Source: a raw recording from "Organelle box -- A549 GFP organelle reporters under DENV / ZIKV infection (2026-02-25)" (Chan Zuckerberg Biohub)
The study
Live A549 human lung adenocarcinoma cells, each well carrying one GFP-tagged organelle marker, were imaged in 3D every 6 h on a spinning-disk confocal, in two uninfected wells, one Dengue-infected well and one Zika-infected well. For this marker there are 9 Zika, 9 Dengue and 18 uninfected fields.

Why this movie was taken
It is one field of the Zika well (D2), part of a collection that allows organelle markers to be compared across infection conditions; it was not chosen for what it shows. Left: GFP-tagged MAP1LC3B, a marker for autophagosomes, as a maximum projection that may not span the whole cell depth (gamma 0.7, fixed contrast; brightest parts can saturate). Right: label-free phase, one plane. No channel reports which cells are infected. There are only 4 frames, at 0, 6, 12 and 18 h after the first; filming began a few hours after virus was added, dose not given. Scale 0.352 µm per pixel. Cells can move, divide or detach unseen between frames. Bleaching, drift and focus are uncorrected. Fields of one well may overlap and are not independent replicates.

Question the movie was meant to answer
Does the amount or distribution of the MAP1LC3B signal, or the cells' shape and number, change over 18 h in a Zika-exposed well, and if so, in which cells?

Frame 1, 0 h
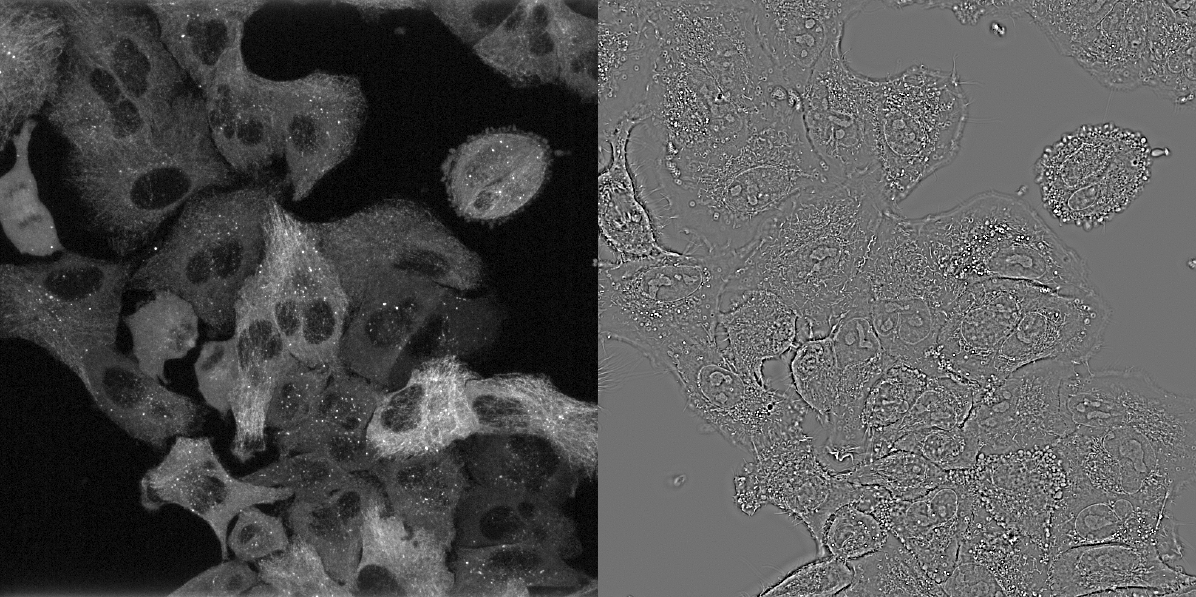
These are A549 lung epithelial cells carrying GFP-tagged LC3B, a protein that normally cycles between a soluble cytosolic pool and a lipid-anchored form on autophagosome membranes. When a cell starts autophagy, LC3B gathers on the growing membranes as puncta, and fusion with lysosomes then clears them. More puncta can therefore mean faster formation or slower clearance. Zika replicates on remodelled ER membranes, and in endothelial cells it has been reported to induce autophagy (PMC5977252) while flavivirus proteases cut the receptor FAM134B and so disable ER-phagy (PMC7670425). The experiment asks whether LC3B shifts as infection proceeds, though nothing here identifies infected cells.

At this point most cells look spread and attached, in a patchy sheet with open gaps. LC3B is mostly diffuse and largely kept out of nuclei, with scattered small puncta in many cells, consistent with modest basal autophagy. Total signal differs several-fold between neighbours, probably from uneven tag expression. In the brightest cells LC3B lies along fine fibres, probably microtubules, which LC3 is known to bind. A compact cell at the left edge is in anaphase: two parallel bars that exclude LC3B, probably the separating chromosome sets, lie about 12 µm apart, with brighter LC3B between them, probably around the spindle midzone. Some cells are therefore still dividing. An isolated, rounded body with a knobbly rim holds two nuclei with a seam between them, so it is probably a pair of cells, recently divided or still spreading.

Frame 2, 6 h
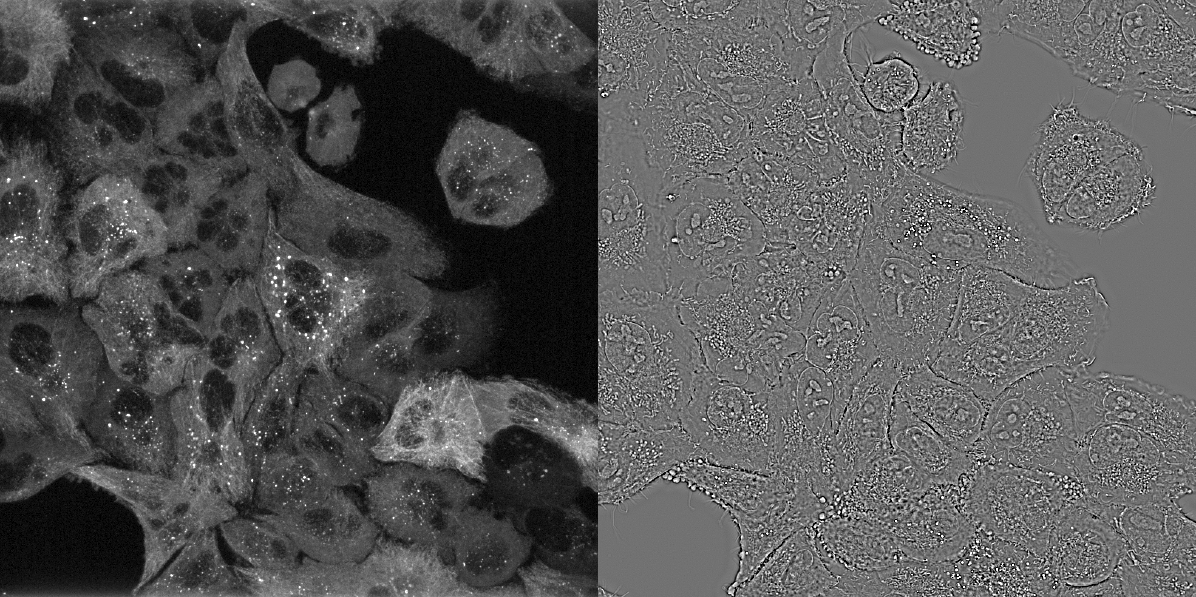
LC3B has shifted partly from the diffuse pool into puncta: many cells now hold more, larger and brighter spots, often grouped beside the nucleus, where autophagosomes typically meet lysosomes. The brightest puncta rose from about 2 to 6 per 1000 µm² of cell. The strongest case is a cell in the middle of the sheet, whose large puncta surround several nuclear profiles, while some neighbours have few. Autophagosomes are therefore probably accumulating, through faster formation or slower clearance, though LC3B can also mark other membranes or aggregates. Zika could drive either, but so could crowding, nutrient depletion or tag expression. Two other fields of the same well rose little over this interval, so the jump may be local. Fine fibres stay sharp in bright cells, so focus alone is unlikely to explain the change.

The cells have also closed much of the gap on the left by spreading, migrating or dividing, with no obvious cell loss. The isolated pair has flattened from about 1000 to 1200 µm², with a clear boundary between its two cells, so they were probably not dying. Two compact cells now lie in the upper gap, possibly rounding for division or recently divided.

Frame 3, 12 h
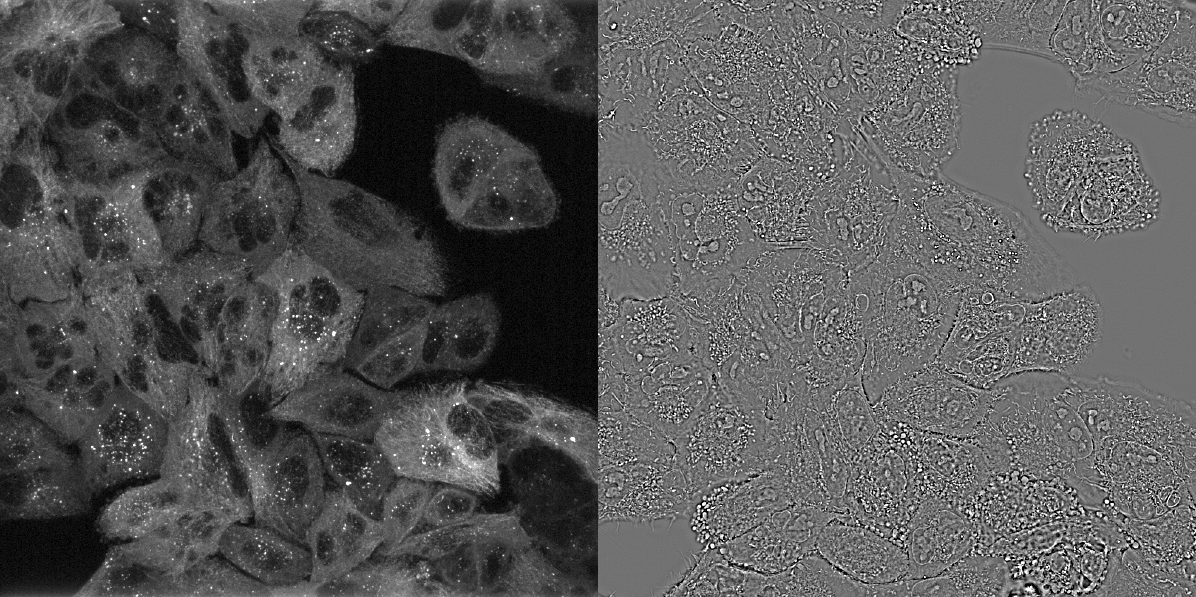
Autophagosome load is shifting cell by cell rather than building up across the sheet, where puncta per cell area have levelled off. The probable same central cell that was packed with large LC3B puncta now has fewer and generally smaller ones, gathered mainly around one nuclear lobe, while its diffuse LC3B remains. Its autophagosomes were probably cleared by lysosomes or dispersed, although some could lie outside the projected depth. Meanwhile the bright, fibre-rich cell has gained a cluster of large puncta beside its nucleus and still shows fibres. This weakens my earlier suggestion of continuing accumulation. Such asynchrony fits uneven infection, but equally fits ordinary variation in autophagy and tag level.

The sheet keeps filling its gaps: a spread cell or cells now occupy the place of the two compact ones, and the lower-left opening has shrunk. The isolated pair has spread further, though its margin is knobbly again and both its puncta and its diffuse LC3B have declined. Along the sheet's lower border some cells are now thick and granular with blebbed margins, and cells at the right edge hold small, round, clear bodies about 4 µm wide, possibly vacuoles. These may be early stress, but there is no widespread rounding or loss, so no clear cytopathic effect yet.

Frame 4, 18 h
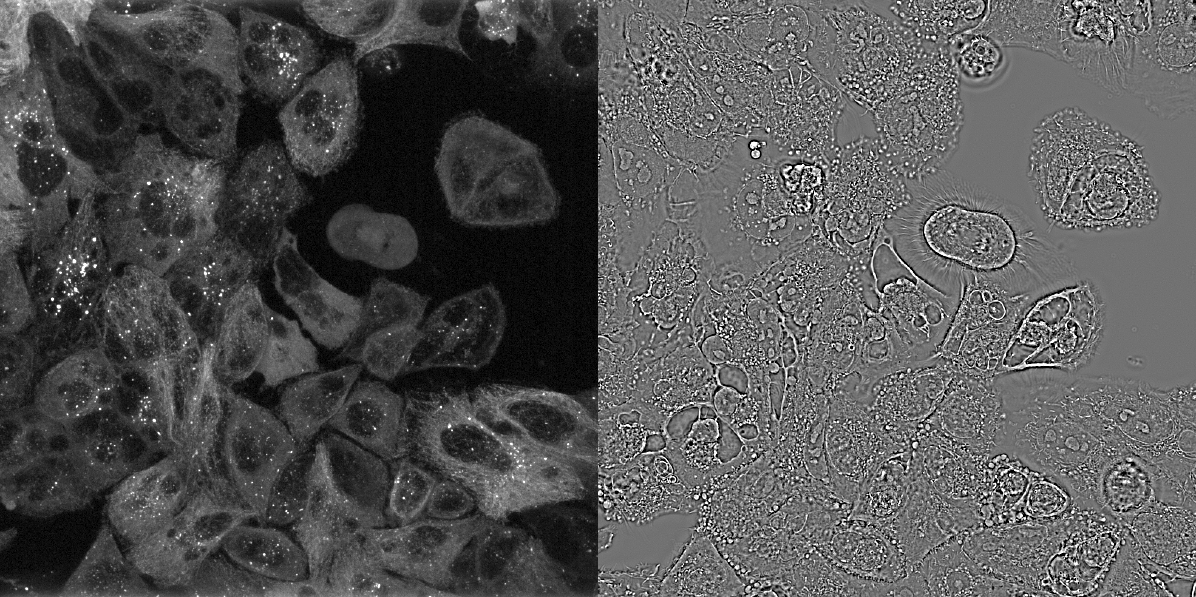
Several cells have become strongly vacuolated, the clearest change in cell structure so far. Smooth, sharply bounded spaces, the largest about 10 to 15 µm across, have appeared where cytoplasm lay at 12 h: around a nucleus in a lower-left cell, beside the nucleus of a compact cell near the sheet's edge, and within a cell at that edge. They exclude most LC3B yet mostly stay brighter than cell-free background and are framed by cytoplasm, so most are probably swollen compartments inside cells rather than gaps. Zika is known to swell the ER into such vacuoles in other cells, leading to paraptosis-like death (PMC6971992), but osmotic or other stress could do the same. A few cells are also raised, rounded and granular, perhaps dying, while most remain attached.

The sheet's edge has reopened, at least partly because a cell is dividing there. Where a broad, spread cell lay at 12 h, a smooth, two-lobed cell now stands, probably the same one, in late anaphase or early cytokinesis. Its radiating retraction fibres mark adhesions left as it rounded. LC3B fills it without nuclear exclusion, with a brighter centre (perhaps spindle microtubules) and almost no puncta. Mitosis is known to repress autophagosome formation (PMC7138195).

Puncta have also nearly vanished from the isolated pair, and its diffuse LC3B has fallen again. Strong clusters mark cells at the left and top, so autophagosome load still differs cell by cell. The puncta-rich central cell is no longer identifiable; nearby cells with mostly diffuse LC3B, one of them vacuolated, could be its daughters or others that moved in.

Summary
LC3B exchanges between a soluble pool and lipid-anchored forms on autophagosomes, so puncta reflect the balance between formation and lysosomal clearance. At 0 h the A549 cells formed a patchy sheet with mostly diffuse LC3B and small puncta, consistent with modest basal autophagy; one cell was in anaphase. The brightest cells also showed LC3B along probable microtubules. By 6 h many cells had more and larger puncta, often beside the nucleus, most strikingly in one central cell. By 12 h that cell, if correctly followed, held fewer and smaller puncta, while the fibre-rich cell had gained a cluster. At 18 h clusters were strong in cells at the left and top but nearly absent from the isolated pair. Autophagosome load thus changed asynchronously, while the field average stayed near its 6 h level. The sheet filled gaps until 12 h, then reopened partly at its edge, where a spread cell had probably rounded and begun dividing. By 18 h several cells held large, clear vacuoles and a few were raised, granular or rounded, suggesting local stress or death without widespread loss.

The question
The movie answers this partly. LC3B distribution changed: puncta rose from about 13 to 18 per 1000 µm² of cell between 0 and 6 h, the brightest from about 2 to 6, then stayed near that level while differing strongly between cells. Mean LC3B within cells fell by about a tenth over 18 h, which bleaching could explain. In two other fields of this well puncta held steady or rose modestly, whereas in three uninfected fields they fell by roughly 40 to 60%. This suggests that puncta persist in the Zika well, but the uninfected fields were sparser and started differently, focus is uncorrected, and fields of one well are not independent. Cell-covered area rose from about 67% to 83% by 12 h, then fell to 77%. Net cell number is uncertain because cells move, divide and cross the borders. Large vacuoles appeared by 18 h here and in both other Zika fields, but not in the three uninfected fields, which fits a viral effect without proving it. Which cells changed can be described by position, but not by infection status.

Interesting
1. Many cells show clustered, lobed dark profiles where LC3B is excluded, clearly at 6 and 12 h. These could be multilobed nuclei, multiple nuclei or adjacent vacuoles. Perinuclear Zika replication sites might deform nuclei, but A549 cells are often aneuploid, and lobed profiles also occur in uninfected fields. Confidence is high in the profiles, low in their cause. Test with DNA, lamin and viral envelope staining in both conditions.

2. At 18 h vacuoles up to about 10 to 15 µm across fill parts of several cells, some crowded around a nucleus. They carry no LC3B coat, so they do not look like enlarged autophagosomes; swollen ER, as reported for Zika in other cells (PMC6971992), is one possibility. Confidence is moderate that most are vacuoles, low in their origin; some spaces could be gaps between retracting cells. Test with ER and membrane markers plus viral staining, imaged every few minutes.

3. The 18 h dividing cell is nearly free of puncta, but its probable predecessor already had few at 12 h, so mitotic loss is not shown. The isolated pair also lost puncta without visibly dividing, and its total LC3B fell by about 40% over 18 h, more than in the field as a whole. Clearance, reduced formation or falling expression could explain this; confidence is moderate. Test with frequent imaging, bafilomycin and a tandem mCherry-GFP-LC3 reporter.

